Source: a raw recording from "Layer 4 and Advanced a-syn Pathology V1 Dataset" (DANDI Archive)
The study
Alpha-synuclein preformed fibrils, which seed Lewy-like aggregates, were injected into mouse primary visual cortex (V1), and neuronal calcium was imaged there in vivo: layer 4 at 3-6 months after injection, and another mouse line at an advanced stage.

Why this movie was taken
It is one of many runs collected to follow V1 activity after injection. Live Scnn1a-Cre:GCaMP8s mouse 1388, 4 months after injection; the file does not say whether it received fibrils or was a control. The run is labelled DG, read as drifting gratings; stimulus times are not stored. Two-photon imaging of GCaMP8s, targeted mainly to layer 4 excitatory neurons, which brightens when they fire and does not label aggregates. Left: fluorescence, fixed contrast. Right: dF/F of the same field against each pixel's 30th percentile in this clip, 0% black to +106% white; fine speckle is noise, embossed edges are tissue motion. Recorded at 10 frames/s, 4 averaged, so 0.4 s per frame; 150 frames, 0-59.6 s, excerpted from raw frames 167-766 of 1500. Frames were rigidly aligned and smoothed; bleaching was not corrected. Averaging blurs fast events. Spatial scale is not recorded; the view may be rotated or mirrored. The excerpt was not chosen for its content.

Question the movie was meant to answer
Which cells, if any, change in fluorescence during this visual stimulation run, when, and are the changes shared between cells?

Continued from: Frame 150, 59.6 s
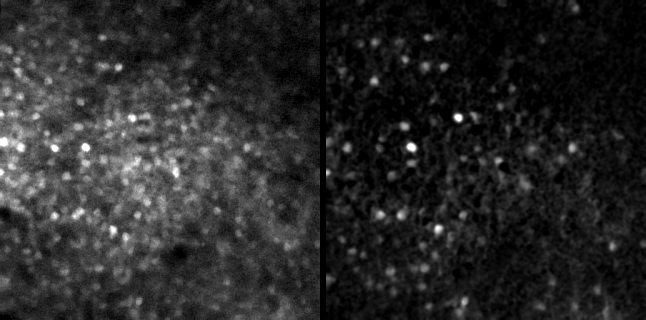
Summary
V1 layer 4 excitatory neurons receive thalamic and local cortical input; their spiking lets calcium in, which brightens GCaMP8s. A sparse set was active at any time, usually about 10 neurons and about 20 at 35-44 s. The population passed through about four active sets, changing most sharply near 16, 31-35 and 45-46 s. Several somata jumped together at 16.4 s. After a quiet stretch at 21.6-24 s, about half the set recruited by 25.6 s was familiar, and the soma dominant at 0 s fired strongly again near 26 s. Another quiet moment at 34.0 s ended with some 15 neurons rising by 34.8 s. Of 25 neurons active at 43.6 s, 23 fell below half by 45.6 s; a different set followed from 46.0 s, two of whose members stayed bright to the end. Within each set, cells rose and fell on their own schedules. A diffuse signal rose and fell across the tissue, probably mixing neuropil activity with focus changes.

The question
Partly answered. Many individual neurons change, and the changes are shared more than single responses suggest. Groups start together at 13.2, 16.4, 31.2-31.6, 34.4-35.2 and 46.0 s, and most active cells switch off together at 21-22 and 44-45.6 s. Sets partly recur: 0-15 s resembles 35-44 s weakly, and 17-31 s resembles the end. Silent somata keep nearly the same brightness across the 45 s change, so a focus jump is unlikely to explain it. Blocks roughly 15 s long could be successive gratings, but a spontaneous run from the same mouse also switches sets collectively, and change times in other visual runs do not line up. Arousal, eye movement or ongoing cortical states therefore remain possible. No response can be assigned to a grating, nor, without treatment identity, to fibrils.

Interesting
1. Neighbouring neurons sometimes exchange activity (18.8, 32.4, 45.6 s), but they are no more opposed than distant ones: among active cells, pairs within about three soma-widths were strongly anti-correlated no more often (18%) than far pairs (22-24%). This argues against local competition and fits largely intermixed tuning, with the weak clustering known in mouse V1 (PMC4974656). Repeated timed gratings would test this.

2. Nineteen responses, in 17 somata, lasted 8 s or more, far longer than GCaMP8s decay after a brief burst, and eight ended together near 44-47 s. Sustained drive is the simplest explanation; altered excitability or slow calcium clearance should not end in step. Layer 2/3 of somatosensory cortex was more active and more synchronous nine months after striatal fibrils (PMC8643497), but this mouse's treatment is unknown. Cell-attached recording during imaging in control and fibril-injected mice could separate these.

3. The diffuse signal changes by up to about a quarter of baseline, in dim and bright tissue alike, and sometimes favours the dense side (13.2, 40.8, 44.8 s). Neuropil in mouse V1 is coherent over at least 200 µm (PMC5519560), so shared input or arousal could contribute. Sideways movement left after alignment is half a pixel or less, but focus shifts cannot be excluded. A calcium-insensitive marker with running and pupil measurements would help.

